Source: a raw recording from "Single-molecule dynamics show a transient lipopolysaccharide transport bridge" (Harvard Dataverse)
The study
The authors put a fluorescent label on one subunit at a time of the LPS transport machine (LptA, B, C, D or E) and film single molecules in bacteria, inferred to be live Escherichia coli. By general knowledge, these proteins carry LPS from the inner to the outer membrane.

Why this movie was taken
It is one of several recordings of labelled LptA, the periplasmic subunit, in untreated cells, collected to measure spot lifetimes. Grey is labelled LptA; tag and exact dye are unknown. TIRF lights only the side of each cell next to the coverslip, and cell outlines are not shown. No stimulus is recorded. The movie has 150 frames, 0.50 s apart (0 to 74.8 s), from the start of a 200 s recording. It is a spot-rich 30.7 µm square crop, enlarged to 0.080 µm per pixel, lightly smoothed, with a static background subtracted and one fixed contrast; the brightest objects saturate. Bleaching and drift are not corrected. Spots are diffraction-limited and can vanish by bleaching, blinking or leaving the lit zone; some may be dye stuck to the glass.

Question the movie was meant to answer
How long do individual LptA spots stay visible in one place in untreated cells?

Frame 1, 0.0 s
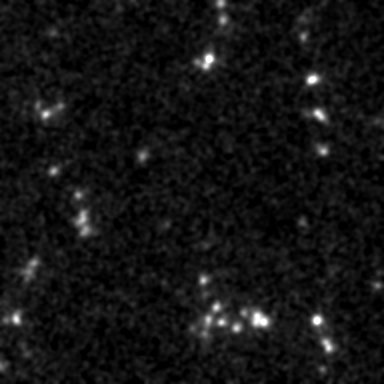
In these cells, LptA is the periplasmic link in the machine that supplies lipopolysaccharide (LPS) to the outer membrane. From other work, LptB hydrolyses ATP beneath the inner-membrane pair LptF and LptG, which extracts LPS and passes it to LptC. LptA's β-jellyroll fold docks between the matching folds of LptC and LptD, making a greasy groove along which LPS slides to LptD–LptE for insertion in the outer leaflet. What this recording probes is how stable that link is: does an LptA molecule stay in a bridge, or repeatedly bind and let go?

At the start, some labelled LptA is confined enough to form compact spots. LptA free in the periplasm should diffuse fast enough to blur into haze, so these spots are probably molecules held in bridges or part-bridges, though dye on the glass could look the same. The LptA spots lie in short rows and groups a few micrometres long, consistent with several sites per rod-shaped cell, although no outlines confirm this. Their unequal brightness, with the strongest merging in the lower cluster, suggests that some contain several labelled molecules or unresolved neighbours, while dim ones may be single. One frame shows only where LptA is, not how long it stays.

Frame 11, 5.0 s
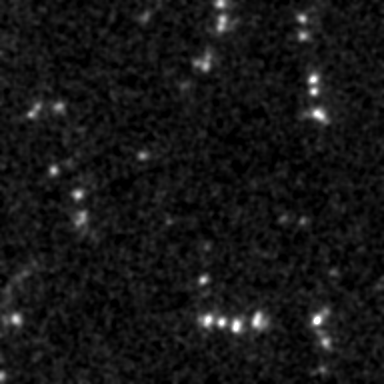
LptA shows two behaviours: some molecules stay put for seconds, while others come and go. Several spots hold the same positions throughout, including the isolated one above the lower cluster and the brightest in the right-hand pair below. Staying put for 5 s fits LptA held in bridges rather than loose in the periplasm, though stuck dye would also persist.

Elsewhere, the lowest spot in the right-hand row drops sharply between 1.0 and 1.5 s and is gone by 2.0 s, and the bright one in the upper-middle group falls to about a third between 2.0 and 3.0 s. These losses, about a second apart and in different groups, could be LptA releasing, or bleaching. A new spot appears in the right-hand row between 4 and 5 s, which bleaching cannot explain; LptA has probably docked there, unless a dark dye recovered. One left-side spot vanishes by 1.5 s and returns to the same place by 4 s, fitting either blinking or rebinding at a reused site. The lower-left pair gives way to a faint streak, probably mobile LptA blurring within a cell.

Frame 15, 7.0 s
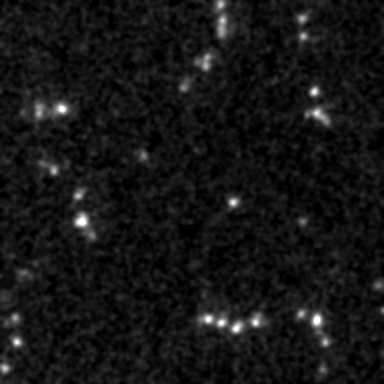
LptA is both leaving and joining sites, so the bridge population is turning over on a scale of seconds while part of it holds. The isolated LptA spot above the lower row, in place since the start, is still bright at 6.0 s and gone by 6.5 s. That abrupt loss fits a single labelled molecule releasing or bleaching after at least 6 s; its true dwell is longer if it was bound before recording began. The top spot of the right-hand row dims at 6.5 s and is gone by 7.0 s while its close neighbour stays, so that whole cell did not leave the lit zone.

Arrivals balance these losses: LptA appears below the lower-left spot by 6.0 s and stays through 7.0 s, probably docking at a vacant site, though dye recovery would look the same. Another spot, faint at 6.5 s and bright at 7.0 s, emerges far from any group, so dye landing on the glass is a real alternative there. The four-spot lower row persists, probably marking longer-held LptA or sites with several labels.

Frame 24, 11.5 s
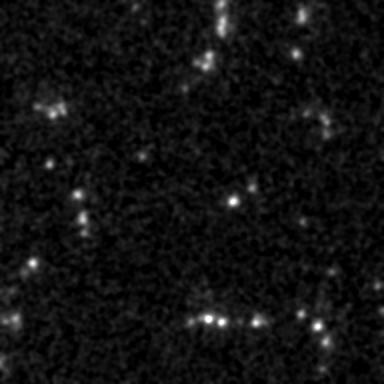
LptA keeps turning over, and two spots now show both ends of a stay. In the right-hand row, the molecule that arrived between 4 and 5 s holds through 10.5 s and is gone by 11.0 s, a visible dwell of about 6 to 7 s. Between the left-hand groups and the isolated central spot, another settles at 7.5 s, first as a blur, stays through 10.5 s and is gone by 11.0 s, about 3 to 4 s. A dim spot lit until 6.5 s about half a micrometre away may be the same molecule, so this could be one LptA shifting position within a cell instead of a fresh docking. Bridge docking and release would explain both stays, though bleaching could have cut either short.

The four-spot lower row no longer holds intact: its third spot is lost between 9.5 and 10.0 s while its neighbours stay, so LptA sites in one group end independently rather than the whole cell moving.

The late arrival I suspected of being stuck dye remains at 11.5 s. Faint LptA beside it from about 8.5 s sharpens into a neighbouring spot by 11.5 s, so a cell there looks more plausible, though still unproven.

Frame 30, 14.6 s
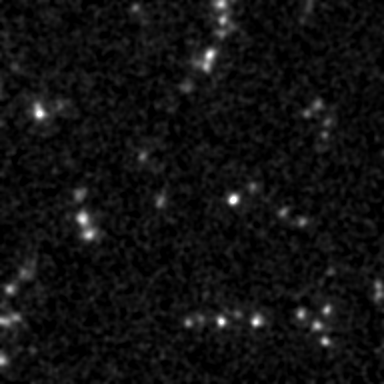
LptA turnover continues, with losses again matched by arrivals, so release and redocking remain plausible alongside bleaching. In the lower row, the brightest LptA spot holds through 13.6 s and is gone by 14.1 s while both bright neighbours to its right stay, so one site ended alone. A bright lower-left spot is lost in the same half-second. The small spot above the left-hand column and the lower of the two upper-right spots weaken at 12.0 s and are gone by 12.6 s.

LptA also gains sites by 13.1 s: one molecule joins the right-hand cluster and another appears beside a spot right of the central pair, both lasting through 14.6 s. These visible stays of at least 1.5 s suggest docking, or dye recovery. The upper-left group blurs and rearranges before a bright spot forms at 14.6 s, probably mobile LptA being captured, but a single frame cannot show that it stays. The central pair persists, fitting long-held LptA or stuck dye.

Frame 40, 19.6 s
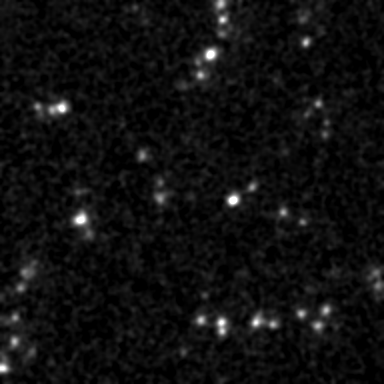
LptA keeps exchanging between mobile and confined states, and the upper-left group now shows that confinement can be brief. The bright spot I read as possible capture at 14.6 s has given way to dimmer spots by 15.6 s, so any capture there was short. LptA then blurs into a band along the group at 17.1 s, probably molecules diffusing within one cell, and a bright spot forms at its opposite end by 19.6 s.

In the left-hand column, the lowest LptA spot, already bright at 14.6 s, peaks near 16 s and is lost between 17.6 and 18.1 s, a visible stay of about 3 to 4 s. The top one largely fades after 18.6 s, while the middle site holds. Left of the central pair, another molecule appears by 17.1 s and is gone by 19.6 s, a visible stay of about 1.5 to 3 s. The lower row gains two sites by 17.6 s that both hold through 19.1 s, while the right-hand cluster loses its lowest by 15.6 s. Release and redocking fit, though bleaching and blinking could contribute. The bright central spot persists, either long-held LptA or stuck dye.

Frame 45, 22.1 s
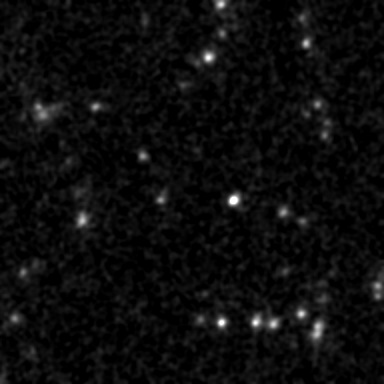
LptA confinement in the upper-left group again lasts only seconds. The bright spot at its end holds through 20.6 s, fades at 21.1 s and is gone by 21.6 s, as LptA blurs along the group and then gathers at the opposite end. Bleaching could remove the spot but not produce this redistribution, so LptA is probably moving between sites within one cell. In line with the group, a molecule emerges faintly at 20.1 s and stays through 22.1 s, probably docking.

Losses outnumber clear gains. The central spot's dimmer partner is lost between 20.1 and 20.6 s while the bright one holds. One of two adjoining lower-row sites also goes dark, and two lower-left spots are gone by 21.1 s. These fit release or bleaching, and too few sites are involved to infer declining bridge occupancy.

The bright upper-middle LptA spot drops sharply at 21.1 s and recovers nearby by 22.1 s, so blinking or rapid replacement could split one apparent stay in two.

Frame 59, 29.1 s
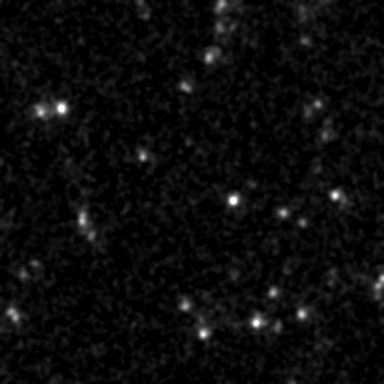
LptA at the left end of the lower row now changes from steady sites to a mixture of spots and haze. The bright spot there, one of the original four-spot row, has held since the recording began and ends in a single step between 24.1 and 24.6 s, a visible stay of at least 24 s. Another spot, about 3.5 µm away, was already emerging at 24.1 s while the first was still lit, so it is a different molecule. LptA blurs into a diffuse patch at 26.6 s, and two compact spots stand there at 29.1 s, one of them close to that newer position. Bleaching can end the long stay but cannot make spots re-form from haze, so LptA is probably being released, spreading and being caught again, although the distance could span more than one cell.

The molecule that emerged in line with the upper-left group at about 20 s stays through 27.1 s and is gone by 28.1 s. Its visible dwell of about 7 to 8 s outlasts the briefer stays seen earlier, though bleaching may have ended it. In the lower row, one of two adjoining sites goes dark by 25.1 s, after about 8 s, while its partner holds.

LptA also gains a site in the left-hand column from 25.6 s and one right of the central spot at 27.6 s, probably by docking. The central spot remains bright, so long-held LptA or stuck dye is still unresolved.

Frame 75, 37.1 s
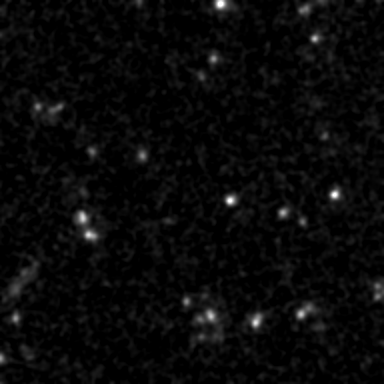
LptA now shows a whole local group emptying and refilling. At the left end of the lower row, one of the two compact spots seen at 29.1 s is replaced by haze by 30.6 s. The site is nearly dark by 35.6 s, then several spots and haze return at 37.1 s. Bleaching alone cannot refill it. Mobile LptA may have spread out of view and been recaptured, but dye recovery or the cell shifting in the lit zone could also do this.

In the upper-left group, LptA's bright confinement moves from one end to the other and back, with a blur between, so capture there still looks brief. Elsewhere, binding lasts longer: a molecule below that group appears by 30.6 s and stays through 37.1 s, at least 6.5 s. The two sites right of the central spot both hold, so the one gained by 28.1 s has lasted about 9 s.

The central spot creeps about 0.2 µm relative to those neighbours, weakly disfavouring firmly stuck dye.

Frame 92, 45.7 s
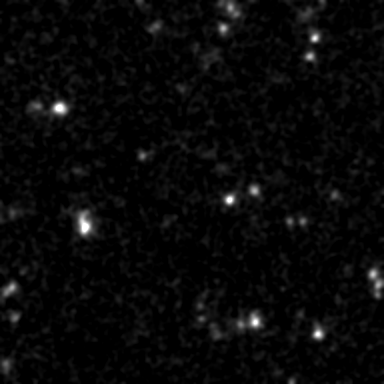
LptA now shows how long a site can keep its signal, as two long stays close within the same second. A spot in the right-hand cluster, lit since about 7.0 s, holds through 42.2 s and is gone by 42.7 s, about 35 s. Right of the central spot, the site filled at about 13 s ends by 42.7 s, about 29 s, while its dimmer neighbour persists. Independent release or bleaching fits both, and unseen replacement could lengthen either. Farther right, one site drops sharply by 41.2 s to a dim remainder, so it probably held more than one label. A spot about 2 µm from the lost cluster site at 45.2 to 45.7 s could be a different molecule.

LptA also condenses from mobile pools. The lower-left streak at 37.1 s gives way to compact spots in the same line by 42.7 s, and the upper one is gone by 45.7 s. In the upper-left group, dim LptA resolves into a bright spot by 42.7 s that holds through 45.7 s. At the left end of the lower row, a site lit from about 37.6 s is gone by 41.2 s, and haze follows at 44.2 s, so capture there is briefer.

Beside the central spot, LptA appears faintly at 38.7 s and stays through 45.7 s, about 7 s and unfinished, roughly 0.4 µm from where the earlier partner sat. The central spot's creep has not clearly continued, so stuck dye remains possible.

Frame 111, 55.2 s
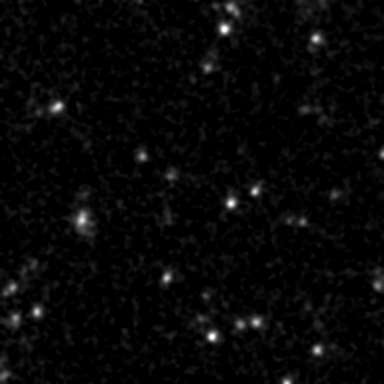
LptA confinement now spans from about a second to well over ten. The site beside the central spot, first occupied at 38.7 s, is still held at 55.2 s, about 16.5 s and unfinished. That fits a stable bridge, unless molecules replaced one another unseen, and shows bleaching need not end every stay within seconds.

At the left end of the lower row, haze condenses into two bright spots at 48.7 s that are gone by 50.2 s. Another bright spot forms by 53.7 s, then one stands about 1 µm away at 55.2 s, probably repeated brief capture of mobile LptA. The lower upper-right spot is lost by 48.2 s; its partner dims to about half its earlier signal from 51.7 to 54.2 s and recovers by 55.2 s without going dark, fitting blinking or exchange of one of several labels. At lower left, LptA appears by 49.7 s and stays at least 5 s. Above and left of the central spot, an isolated molecule brightens at 52.2 s and has nearly gone at 55.2 s, about 3 s, while another settles between the left-hand column and the lower row at 54.7 s.

The central spot dims for about half a second at 54.2 s, recovers, and has crept again by up to 0.2 µm. Firmly stuck dye looks less likely, though an unresolved second molecule could shift its centre.

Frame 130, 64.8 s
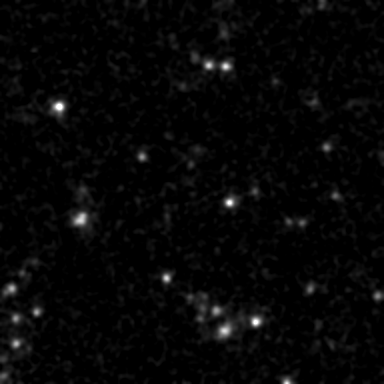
LptA's long stay beside the central spot now has an end: the site first occupied at 38.7 s holds through 56.7 s and drops sharply by 58.2 s, a visible dwell of about 18 to 19.5 s. A faint remainder persists, so one of several labels probably bleached or released, rather than the whole site emptying.

In the upper-middle group, LptA smears into a streak at 56.7 s. One site then fills by 58.2 s and holds through 64.8 s, when its neighbour, occupied before the smear, is bright again. That fits release, diffusion and recapture at a reused site.

The lower row shows the contrast within one neighbourhood: its right-hand LptA site holds throughout, while bright spots to its left dissolve into haze by 60.2 s, and a compact one forms by 64.8 s. At far right, LptA shines at one site at 60.2 s, then about 2 µm away from 61.7 to 63.3 s, either a hop or a different molecule.

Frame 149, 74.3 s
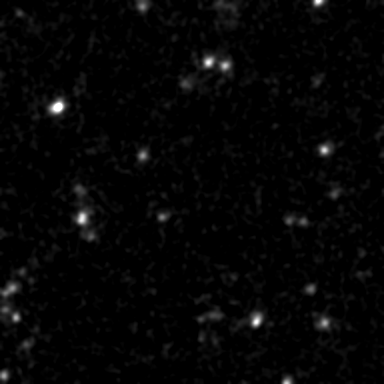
The bright central LptA spot, the late arrival of 7.0 s, ends here: it holds through 67.3 s and is gone by 67.8 s, a visible stay of about 60 s. Release or bleaching fits, and stuck dye can bleach just as abruptly, so that doubt remains. Its faint neighbour brightens again in the same half-second and then flickers, and LptA fills a dimmer site about 1.4 µm away from 69.3 to 73.3 s, possibly redocked or different molecules. Another isolated spot, settled between the left-hand column and the lower row since 54.7 s, keeps a steady signal through 72.3 s and vanishes in one step, about 18 s, as one label bleaching or one molecule releasing would.

Even these are not the longest stays. The lower row's bright right-hand site and a dim site right of the central position have been lit in every frame since the start. Such steady signals could be LptA in very stable bridges, stuck dye or unseen replacement.

In the lower row, the bright spot to the left of that site ends by 71.3 s, then two spots appear at 72.8 s and are gone by 74.3 s, probably brief recapture. Further right, haze gives way to a compact spot at 73.8 s. One upper-middle site empties by 65.3 s, partly refills from 68.8 s and is bright by 74.3 s while its partner holds, fitting rebinding or blinking.

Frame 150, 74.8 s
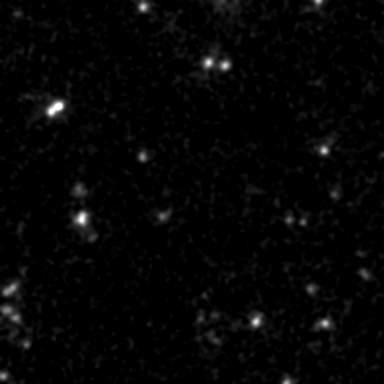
Over this last half-second most LptA stays where it was, as expected if many bridges outlast a single frame. The upper-middle pair, the middle site of the left-hand column and the bright lower-row site all hold, and the compact spot further right that formed out of haze is still there.

The clearest change is in the upper-left group, where one bright, elongated LptA spot resolves into two adjoining ones roughly 0.6 µm apart. The second position already carried signal at 74.3 s and brightens by about half, while the original position stays saturated. LptA has probably been added or has settled more firmly at a neighbouring site in the same cell, instead of arriving at an empty one. Dye recovery would look the same, and one frame cannot show that it stays. At the left end of the lower row, a short streak breaks into fainter patches, fitting LptA that is still diffusing.

Spots still lit here have unfinished stays, so their true dwell times remain open.

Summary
LptA is thought to complete the bridge that carries LPS across the periplasm, so each compact spot is probably LptA held in a bridge or part-bridge, while haze and streaks are probably mobile LptA. Throughout the movie, LptA exchanged between these states without a recorded stimulus. By 11.5 s, molecules were leaving and joining sites independently within groups. The upper-left group blurred and re-formed repeatedly, for example at 17–22 s. The left end of the lower row lost a spot held for at least 24 s at 24.6 s, cycled between haze and spots, nearly emptied at 35.6 s and refilled at 37.1 s. Other sites kept their signal far longer: 29 s and 35 s for two that ended near 42.7 s, about 60 s for the central spot (7.0–67.3 s), and the whole recording for a few. Diffuse background faded steadily and the number of spots per frame fell by about a quarter, so bleaching was probably depleting the label. Continual arrivals show that it was not the only process, although they include possible dye recovery. LptA therefore appears to be held with very unequal stability, mostly for seconds and at a minority of sites for tens of seconds.

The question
The movie answers partly. Among spots lit for at least 1.5 s whose start and end both fell inside the recording, the median visible stay was about 3 s and a tenth lasted longer than about 13 s. Blinking and crowding break some stays, and brief ones are easiest to see whole, so this leans short. A second untreated LptA recording gave a similar median (2.5 s). Clear examples are 3–4 s (7.5–10.5 s), 6–7 s (from about 4.5 to 10.5 s), 7–8 s (20–27 s), 18 s at an isolated site (54.7–72.3 s), 18–19 s (38.7–56.7 s), 29 s (13–42 s), 35 s (7–42 s) and about 60 s. At least two sites, including the lower row's bright right-hand one, were lit in every frame, so their stays exceed 74.8 s unless molecules were replaced unseen. Bleaching, blinking, unseen replacement, unfinished stays and stuck dye prevent reading these as true binding times.

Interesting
1. LptA sites may be reused. A left-side site went dark from 1.5 to 3.5 s and refilled at 4.0 s, and an upper-middle position emptied and refilled while its partner held (65.3–74.3 s). Fixed LptC or LptD partners could recapture LptA, but blinking looks similar, and some refills are not exact: successive spots beside the central one lay about 0.4 µm apart. Confidence: moderate to low. Test: two-colour imaging with LptD, with blinking measured in fixed cells.

2. LptA stability may differ between neighbourhoods. The left end of the lower row cycled through haze and brief spots while the right-hand site held. This could separate partial docking from complete bridges, or mobile LptA from stuck dye. In vitro, LptA binds LptC (about 4 µM) more tightly than another LptA (about 29 µM) [PMC5575297], so contacts of unequal strength are plausible. Confidence: moderate for the difference, low for its cause. Test: cell outlines, label-free controls, and LptA mutants unable to bind LptC or LptD.

3. Long-held LptA may wander. The central spot moved about 0.2 µm between 7 and 20 s, then about 0.3 µm, partly back, between 29 and 55 s, while other persistent spots stayed within about 0.1 µm. A bridge might move slowly within the envelope, or an unresolved second molecule might shift its centre, as its brief dimmings allow. Confidence: low. Test: drift-corrected tracking with fiducials and co-tracking of LptD.

